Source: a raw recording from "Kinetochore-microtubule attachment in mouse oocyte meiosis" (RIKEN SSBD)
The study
The authors ask how the stability of kinetochore-microtubule attachments is regulated in space and time during meiosis I in mouse oocytes, and examine the part played by Aurora B and C kinases (B/C).

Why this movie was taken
It is one of a set of recordings of oocytes expressing a FRET sensor of Aurora B/C activity fused to histone H2B, which places it on chromosomes. The archive says 500 nM AZD1152, an Aurora kinase inhibitor, was added 1.5 h after nuclear envelope breakdown. The frame of addition is not recorded, the set may include untreated controls, and whether this oocyte was treated is unsure. Left: confocal fluorescence, maximum projection of 5 planes 5 µm apart; green is the donor channel, magenta the acceptor, scaled separately, so hue is not a calibrated FRET ratio. Right: transmitted light, middle plane. 47 frames, about 5.03 min apart, 0 to 231.3 min; 0 is the first frame, whose meiotic stage is not recorded. Field 30 µm, 0.119 µm per pixel. Smoothed, gamma 0.8, fixed contrast; bleaching uncorrected. Whole-field jumps are probably microscope re-centring.

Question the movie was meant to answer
Does the sensor signal on the chromosomes change over time, with or without the inhibitor, and how are the chromosomes arranged meanwhile?

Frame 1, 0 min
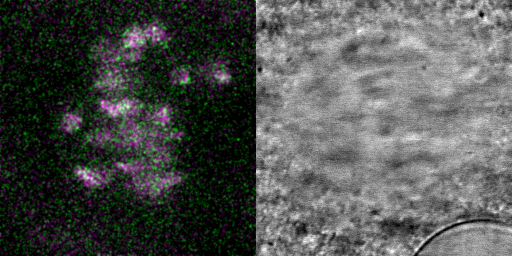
This is a mouse oocyte in meiosis I, when 20 bivalents, each a pair of homologous chromosomes held together by crossovers and cohesin, must be attached to opposite spindle poles. Mouse oocytes lack centrioles and build the spindle from many microtubule-organising centres, so early attachments are often wrong. Aurora B/C phosphorylates outer kinetochore proteins and loosens their grip on microtubules, allowing errors to be corrected; phosphatases oppose it, and attachments stabilise over hours. The H2B-anchored sensor reports that balance along the chromatin rather than at the kinetochore itself; in commonly used designs of this type, phosphorylation lowers FRET. If AZD1152 was given, kinase activity should fall, but one hue-coded frame cannot reveal the level.

The oocyte is past nuclear envelope breakdown, probably in prometaphase: the bivalents are condensed and spread over a loose band roughly 20 µm long, with several lying well off it on both sides. They sit in a clear, faintly streaked zone from which the cytoplasmic granules are excluded, as expected of a spindle. The streaks run across the chromosome band, suggesting a bipolar axis with the band as a forming, still disordered plate. Microtubules are unlabelled, so this is inference. Both sensor channels mark the same chromosomes, dimly and noisily.

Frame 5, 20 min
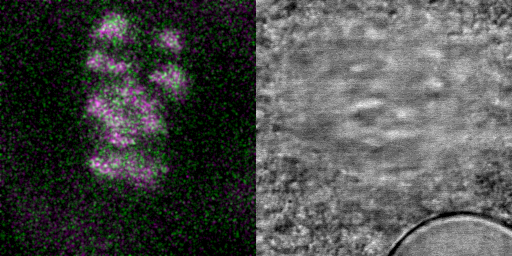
The bivalents are congressing: spindle forces are drawing stragglers toward the midzone, so the chromosomes now span about 12 µm along the inferred spindle axis instead of about 20, while the band stays roughly 20 µm long. The two outlying bodies on one side move in as a pair by about 2 µm in the first 5 min, close on the band and blend together by 10 min, then remain beside it. The lone body opposite lingers until 15 min and is no longer separate at 20 min.

The narrowed band resembles, seen side-on, the prometaphase belt that mouse oocytes form around the spindle about 2.5 h after nuclear envelope breakdown [PMC4319955]. Such moves probably combine kinetochore motors, chromokinesins on the arms and shifting microtubule attachments. Congression does not prove that homologs are correctly bi-oriented, because laterally attached bivalents can also congress. Alignment is incomplete: near one end of the band, a body separates from the chromosome cluster by 15 min and sits off to the side, suggesting that positions are still being adjusted.

The sensor balance stays within the 2-3% frame-to-frame scatter, giving no sign that kinase activity is falling.

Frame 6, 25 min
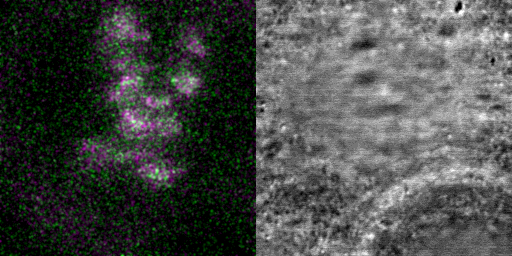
The bivalents have not settled into a compact plate, and alignment shows no clear net progress over these 5 min. The two bodies beside the band keep roughly the same distance from the main chromosome group, so their apparent outward shift is mostly movement of the group as a whole, by about 2 µm, and they are neither joining the plate nor being lost from it. Near one end of the band, dim chromatin now extends about 3 µm further toward the opposite pole side, widening the set to roughly 15 µm along the inferred axis.

This could be a bivalent being pulled poleward as attachments change, or a tilt of the band. However, the transmitted image has also changed focus (the large round body lost its sharp rim), and with planes 5 µm apart, that alone could alter which chromosomes look distinct. The granule-free spindle zone persists. Both sensor channels still mark the chromatin, with no reliable change in their balance, so kinase activity and treatment remain undetermined.

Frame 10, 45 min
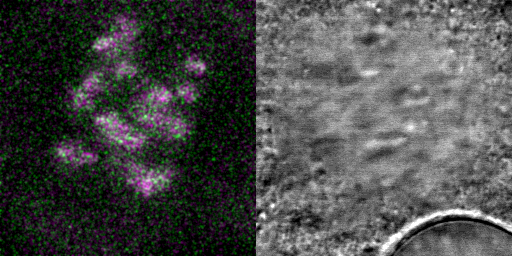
The oocyte is still in a prometaphase-like state, and its bivalents are dispersing along the inferred spindle axis instead of tightening into a plate. The set widens from about 15 to 18 µm while the band stays roughly 20 µm long, and a gap opens in its middle. The clearest single move is near one end, where an elongated body about 5 µm long, still linked to its neighbours at 35 min, detaches by 40 min and lies farther poleward at 45 min. It corresponds to the dim extension seen at 25 min, and its persistence through alternating focus favours a real displacement over a focus effect.

Unequal pulling as attachments form and fail probably drives this. In untreated mouse oocytes most bivalents begin bi-orienting about 20 min after the belt forms and oscillate within 8 µm of the equator [PMC4319955], so a spread of about 9 µm to either side need not mean that correction has failed. Known Aurora B/C inhibition also disturbs alignment, and a tilted ring of bivalents around the spindle could produce the gap.

The balance leans about 4% toward the acceptor compared with the first 25 min, hardly more than the frame-to-frame scatter. The donor signal on chromatin has not fallen, so donor bleaching is not a good explanation, and so small a lean says little about kinase activity.

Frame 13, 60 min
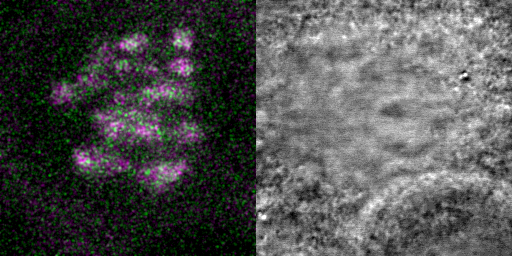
The bivalents are still being repositioned along the inferred spindle axis and show no net progress toward a plate: the set remains about 18 µm wide and roughly 20 µm along the band. Between 50 and 55 min a file of three bodies on one flank shifts poleward together by about 2.5 µm, keeping its spacing of 3-4 µm, and the chromosomes at that end of the band lean the same way by about 1.5 µm, while those at the other end hardly move. So coordinated a shift suggests that part of the spindle or chromosome set tilted or sheared, more than that one bivalent was pulled away from its neighbours. By 60 min the elongated body that detached earlier lies about 1 µm closer to the nearest chromosomes. However, bodies at the opposite end of the band shift just as far, so its return is unproven.

Much of the chromatin now forms streaks parallel to the axis. Homologs pulled toward opposite poles would stretch bivalents this way, but overlapping neighbours, or the softer focus at 60 min, could look the same, so bi-orientation is unproven.

The sensor balance shows no change beyond noise. Ongoing movement alone cannot tell normal error correction from Aurora B/C inhibition.

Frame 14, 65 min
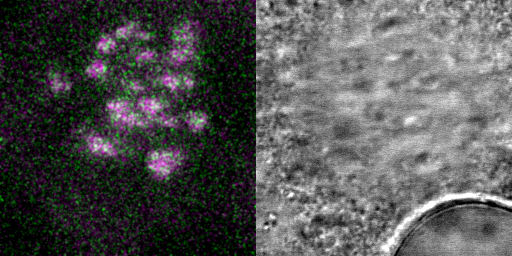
The bivalents remain unaligned, still spread about 18-19 µm along the inferred spindle axis and nearly as far across it. Most of their shared displacement of about 1 µm is drift of the whole group. What changes is their form: several streaks resolve into compact, separate bodies. At the far end of the band, an elongated body about 6 µm long shortens to about 4 µm around nearly the same centre, and its neighbour there becomes rounded too.

Bivalents recoiling as kinetochores lose their grip on microtubules would shorten like this, as would rotation or neighbours moving apart. However, focus has shifted, restoring the large round body's sharp rim, so part of the streaking was probably blur. This weakens my 60 min reading of streaks as stretched bivalents.

The most poleward body now looks isolated, mainly because the dim chromatin linking it to its neighbours is gone; it has barely moved outward. The granule-free zone persists, so the spindle probably does too. The sensor balance shows no reliable shift in kinase activity.

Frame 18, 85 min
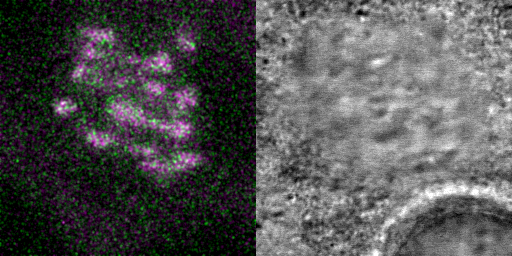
The bivalents still fail to form a plate; the spindle keeps rearranging them, and the set remains about 17 µm wide along the inferred axis. At one end of the band, chromosomes on the two sides draw apart, from roughly 6 to 10 µm, mostly after 75 min. The most poleward body shifts about 3 µm along the band, with little steady movement along the axis, as if sliding over the spindle's flank or carried by its rotation.

At the other end, the compact body seen at 65 min lengthens progressively from 4 to about 7 µm and resolves into connected lumps. Opposing pull on homologs could stretch it, but two overlapping bivalents sliding apart would look similar. Focus softens again, yet other bodies are compact at 85 min, so blur alone is an unlikely cause.

These uncoordinated movements do not look like anaphase and fit unequal or changing attachments. The sensor balance shows no reliable change, leaving kinase activity and treatment unresolved.

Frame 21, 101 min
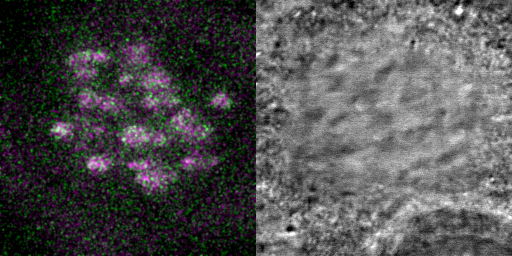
The spindle is still exchanging bivalents between its midzone and flanks rather than aligning them. A body on one flank is drawn inward about 5 µm, cutting the gap across that end of the band from about 10 to 6 µm and reversing the separation I described at 85 min. On the same side, nearer the middle, another body moves steadily outward, by 4-5 µm relative to the outlier across the spindle between 85 and 101 min, widening the set to about 21 µm. The chromosomes' shared shift of nearly 3 µm is drift.

Opposite moves on the same side suggest that each bivalent responds to its own attachments. Known error correction produces this, but so could unstable attachments or failed alignment under Aurora B/C inhibition.

At the other end, the lumpy 7 µm body has given way to two separate bodies by 96 min, favouring overlapping bivalents over one stretched bivalent. A long central streak also breaks into compact lumps before focus visibly softens at 101 min. The sensor balance shows no reliable change, so kinase activity remains unresolved.

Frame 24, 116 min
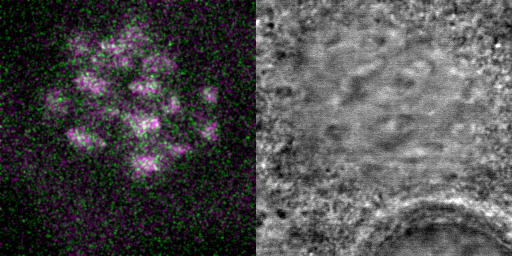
The spindle is still redistributing individual bivalents, and no plate forms: the set remains 20-21 µm wide along the inferred axis. The gap across one end of the band closes by 106 min, continuing the inward movement seen at 101 min. On the same flank, nearer the middle, two neighbouring bodies part from roughly 2.5 to 5 µm. Dim chromatin bridges them at 106 min, and by 111 min the outer one stands alone near the earlier outlier. They could be separate bivalents under unequal pull or homologs of one stretched bivalent, but a single pair moving apart is not evidence of anaphase.

Across the spindle, a compact body about 2.5 µm long lengthens abruptly to 4.5 µm between 106 and 111 min and stays long. The transmitted focus barely changes over that step, so blur is unlikely; tension on homologs, rotation or an overlapping neighbour could explain it. Several transmitted-light bodies coincide with sensor-marked chromatin, confirming that chromosomes lie within the granule-free zone. The sensor balance shows no reliable change, leaving kinase activity unresolved.

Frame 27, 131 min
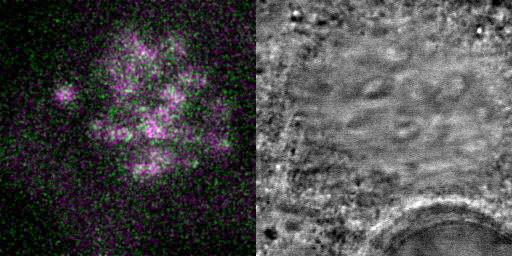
The spindle has drawn several bivalents on one flank back toward its midzone but left a single body behind. Measured against the pair on the opposite flank, the neighbouring chromosomes on this side move inward by about 2-3 µm, mostly between 121 and 126 min. The body left behind stays about 18 µm from that pair throughout, so its growing isolation reflects its neighbours leaving rather than its own poleward movement. Its distance to the nearest of them in the upper part of the band grows from about 4.5 to 7 µm.

One explanation is that these neighbours gained more balanced attachments while the outlier stayed tethered mainly to one pole. Spindle rotation could also shift several chromosomes together, and the outlier's abrupt sharpening at 126 min suggests a change in depth. The full set remains about 20 µm wide, so this is partial congression, not a plate.

Much of the chromatin merges into a diffuse mass by 131 min, which overlap or defocus could explain. The sensor balance shows no reliable change, so kinase activity and treatment remain unresolved.

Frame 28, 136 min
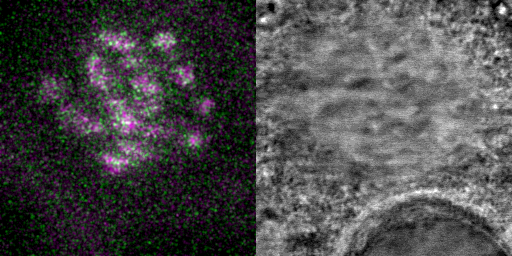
The bivalents remain scattered over about 20 µm along the inferred spindle axis, with no plate forming and only modest repositioning. The diffuse mass of 131 min resolves into separate bodies, including a curved one about 4-5 µm long on the inner side of the outlier. Many match earlier positions once a shared drift of about 2-3 µm, also seen in the large round body, is removed, so their merging was mostly defocus or overlap rather than real clustering.

The outlier becomes less isolated: dim chromatin now reaches to within about 3-4 µm of it, against 5-6 µm before, though it stays about 18 µm from the opposite pair. Its neighbours may be shifting back poleward, which would weaken my idea that they had gained balanced attachments; a depth change could also reveal them. Several bodies now ring the group's edge, possibly lying around the spindle surface, but central chromatin remains.

The granule-free zone persists. The sensor balance shows no reliable change in kinase activity.

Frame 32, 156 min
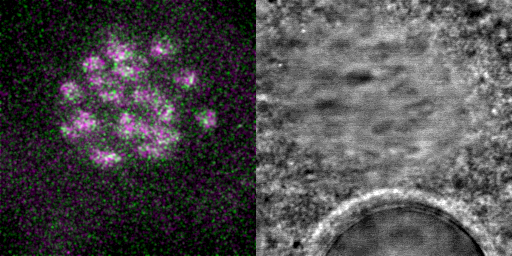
The spindle is again recovering bivalents from its flanks, one at a time and at different rates. On the flank with the pair, the member nearer one end of the band moves inward relative to its partner by about 4 µm along the inferred axis. It moves steadily, roughly 0.2 µm/min, and by 156 min merges with the chromatin there, leaving its partner as the lone outlier. Across the spindle, the former outlier stays about 18 µm from that partner until 146 min, then closes to about 16 µm and becomes part of the group's edge. It is therefore not held permanently near one pole.

Independent timing suggests that each bivalent changes its own attachments, though slow spindle rotation could contribute. The set narrows only from about 20 to 18 µm, so this is partial congression without a plate. The crisper bodies at 156 min probably owe something to sharper focus.

The chromatin brightens by about a tenth in both sensor channels together, which fits denser packing, sharper focus or more sensor. Their balance does not change, so the brightening is not a sign of altered kinase activity.

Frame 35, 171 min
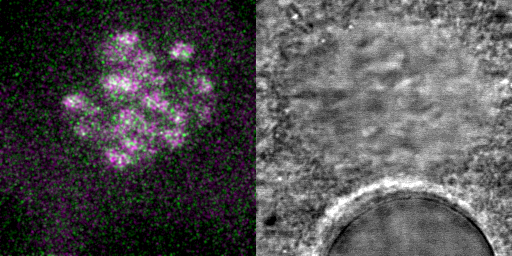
The spindle draws its remaining lone outlier back beside its flank neighbours, while still forming no plate. At 156 min this bivalent lay about 2.7 µm farther poleward than its nearest neighbour on that flank. By 166 min the lead is under 1 µm, mostly lost after 161 min. Their separation also falls, from about 5 to 3.5 µm, although both look dim at 171 min. Like the outlier opposite, this bivalent is not permanently held near a pole, which fits a changed attachment, although rotation could contribute.

On the opposite flank, one compact body becomes more isolated as neighbouring chromatin merges inward. The chromosomes now suggest a central group about 10 µm wide with a few bodies on each side, but overlap and shifting focus could exaggerate this. The whole set still spans about 17 µm along the axis and about 16 µm across it, shorter across than the earlier 20 µm.

The chromatin brightens slightly further in both sensor channels, without a reliable change in their balance. Prolonged misalignment could follow Aurora B/C inhibition, but the sensor gives no support for it here.

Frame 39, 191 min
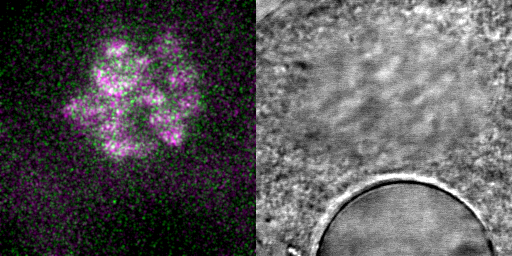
The bivalents draw closer together along the length of the band, but there is still no narrow plate. The end-to-end distance between two landmark bodies falls from about 14 to 13 µm by 176-181 min, then to about 12 µm at 191 min. The width along the inferred axis holds near 18 µm until 186 min and reaches about 16 µm only as focus changes. On one flank, the isolated body becomes linked by dim chromatin to the group from 186 min, through inward movement of its neighbours, overlap or blur.

Chromatin-poor spaces come and go within the set. One on the flank at 181 min is filled by 186 min, when another, about 3 µm across, opens near one end and persists at 191 min with bodies curving around it. Bivalents may lie partly around the spindle surface, as in the ring known from early mouse prometaphase, but shifting spaces do not make a stable ring. A tilted spindle would give a similar view, and the transmitted-light streaks turn from about 15 to over 30 degrees oblique at 191 min, suggesting rotation. My earlier widths may therefore overstate misalignment.

The chromatin brightens by roughly an eighth in both sensor channels, more than in earlier intervals, while their balance does not change. Packing closer together and added sensor could both do this; a change in kinase activity would shift the balance.

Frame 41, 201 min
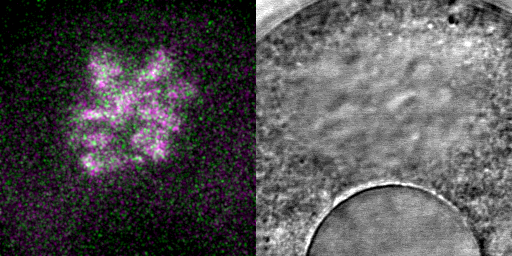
The spindle draws in a chromosome that protruded from one flank, but it still forms no compact plate. Relative to a compact body across the set, the protruding body moves inward stepwise from about 12.5 to 10 µm, so it ends level with its neighbours. The whole set narrows slightly, to about 14-15 µm along the inferred axis. A change in that bivalent's attachment could explain this, as could rotation.

Elsewhere the bivalents rearrange into two loose arms at each end of the band, still joined by chromatin in the middle. The gaps between arms fluctuate around 6-8 µm without growing steadily, so this is not evidence of anaphase. The chromatin-poor space narrows by 196 min and loses its clear outline, which further weakens the case for a stable ring around the spindle.

The granule-free zone persists, and part of the shift is shared drift. Chromatin brightens by nearly a tenth in both sensor channels as the set tightens, but their balance shows no reliable change that would point to altered kinase activity.

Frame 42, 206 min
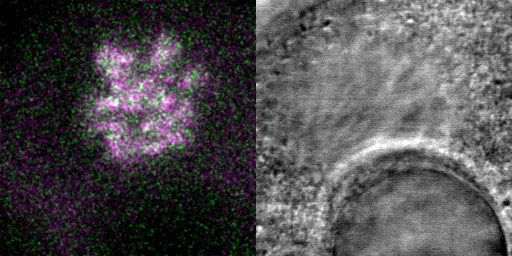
The spindle still holds its bivalents in a broad, disordered set rather than a plate, about 15 µm across in each direction, unchanged from 201 min. Most of the shift is shared. It increases from about 2 µm at the end of the band farther from the large round body to nearly 3 µm at the near end and in the round body itself, which suggests that the oocyte turned or tilted slightly as well as drifting.

The clearest rearrangement is at that near end: the body at the tip of one arm shifts inward by about 1-1.5 µm relative to its flank neighbour, and dim chromatin now fills more of the gap to the opposite arm. Changed attachments could do this, but rotation and softer focus could account for much of it. The paired arms described at 201 min were therefore not a stable arrangement at this end, while the gap at the other end stays near 6 µm, with no sign of anaphase.

The sensor balance shows no reliable change, leaving kinase activity and treatment unresolved.

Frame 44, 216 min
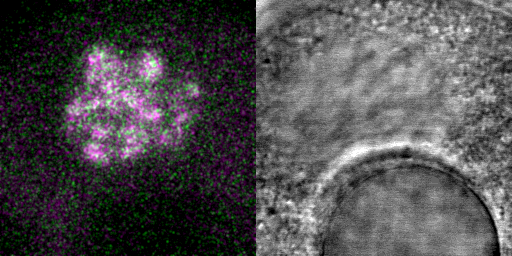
The spindle loses some of its recent narrowing: the set spreads along the inferred axis from about 14 to nearly 16 µm, almost all between 211 and 216 min, and still shows no plate. On one flank a dim chain of bodies now stands apart from the central chromatin; its outermost member lies about 1.5 µm farther out relative to the two arms at the far end. The opposite edge moves outward by a similar amount, with the shared drift removed.

Focus was about equally soft at 206 and 216 min, so blur alone is unlikely. Movement outward on both sides would fit bivalents pulled unequally by changing attachments, but tilting of a loose chromosome group could also widen it. A single step outward shows that the narrowing is uneven, without showing that congression has been undone.

The arms at the far end come closer at 211 min and return to about 6 µm, showing no progressive separation or anaphase. The sensor balance shows no reliable change, so treatment remains undetermined.

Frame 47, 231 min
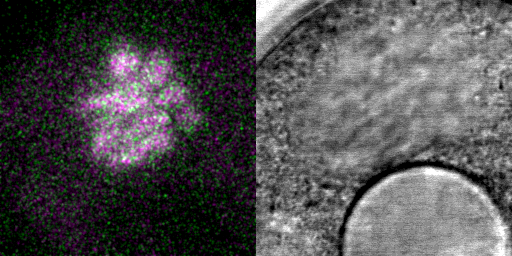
The spindle draws its bivalents in again, so the spread at 216 min was temporary, but the recording ends without a narrow plate. The arms at the far end converge from about 6 to 4 µm, starting before the clear refocusing at 231 min, and the set narrows along the inferred axis from about 16 to 14 µm. On the flank with the dim chain, the bodies nearer the large round body merge with the central chromatin by 226 min, while the outer ones stay apart. Changed attachments could cause this, but so could rotation, and blur hides boundaries. A streak about 6 µm long lies roughly along the axis on the opposite flank, either a stretched bivalent or overlapping neighbours.

No two sets of homologs separate, so anaphase is not seen. The chromosomes end in their most compact arrangement, about 12 by 14 µm, which fits slow, unfinished alignment. A companion oocyte with an equally flat sensor balance ends almost as compact (11 by 14 µm), so lack of a plate is not by itself evidence of Aurora B/C inhibition.

Chromatin is now about 1.6 times as bright as at the start in both channels, but their balance has stayed within about 4%. In two companions it rose 1.8-2 fold within 45 min, as expected if inhibition dephosphorylates the sensor. No such response occurred here, so this oocyte was probably untreated, although inhibition complete before the first frame cannot be excluded.

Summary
In meiosis I, the mouse oocyte's spindle must attach the homologs of 20 bivalents to opposite poles. Aurora B/C is known to loosen wrong attachments so they can be corrected. Here the bivalents began condensed and scattered within a granule-free zone that is probably the spindle. Stragglers were drawn inward by 20 min, narrowing the set along the inferred axis from about 20 to 12 µm, into a band like the prometaphase belt of other mouse oocytes. It widened again to 18 µm by 45 min and 20-21 µm by 101-116 min. Single bivalents moved out and back at different times, and at 50-55 min one end of the set shifted together. A lone outlier at 131 min had rejoined the group's edge by 156 min, and one opposite returned by 166 min. The set then contracted to about 12 by 14 µm by 231 min, with a brief spread at 216 min. No narrow plate or anaphase appeared. Individually changing attachments probably explain much of this, but spindle rotation, overlap and focus changes contributed, and microtubules and kinetochores were unlabelled.

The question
The movie answers most of it. The balance between the sensor's channels on chromatin stays within about 4% throughout, against a frame-to-frame scatter of 2-3%. The same measurement in two companion oocytes finds the acceptor-to-donor signal rising 1.8-2 fold within 45 min, the direction expected when Aurora B/C is inhibited, because phosphorylation lowers FRET in sensors of this type [PMC4798973]; a third companion is flat. So no strong loss of kinase activity begins during this recording, and this oocyte was probably an untreated control. Inhibition complete before the first frame cannot be excluded, because each movie is scaled separately. What does change is brightness: from about 140 min both channels rise together, to about 1.6 times the starting level on chromatin. The bivalents are scattered at 0 min, dispersed along the axis at 60 min, loosely clustered with an outlier at 131 min, and progressively more compact at 191 and 231 min. The flat companion ends almost as compact (11 by 14 µm), whereas one responding oocyte stays more scattered and the other divides with chromosomes strung through the cleavage region. Slow alignment here is therefore not evidence of inhibition.

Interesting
1. The spindle may turn parallel to the oocyte surface. Its streaks lie within about 20 degrees of their starting direction for most of the recording but run 25-35 degrees oblique at 191 and 231 min, roughly parallel to the cell edge that enters view. This could be reorientation or early migration, or the whole oocyte turning. Confidence is moderate for the turn and low for migration. Test: label microtubules and actin, and image the whole oocyte.

2. The oocyte may still be making sensor. Haze close to the chromosomes rises about 1.5 fold by 85 min and nearly 2 fold by 171 min, and the total chromatin signal later rises about 1.4 fold. Packing cannot raise the total, but chromosomes moving into better-sampled planes, and out-of-focus light, could contribute. Confidence is moderate. Test: block translation after expression, image with finer planes, and measure cytoplasm far from the chromosomes.

3. The chromosomes end close to the large round body: their projected gap shrinks from roughly 5 to 1-2 µm. It may be an injected oil droplet, since all three companion oocytes show a similar body, and it could crowd the spindle. Confidence is moderate for the approach and low for any effect, because a companion compacts as much after its droplet has left the field. Test: use 3D imaging and compare oocytes with the droplet at different distances.

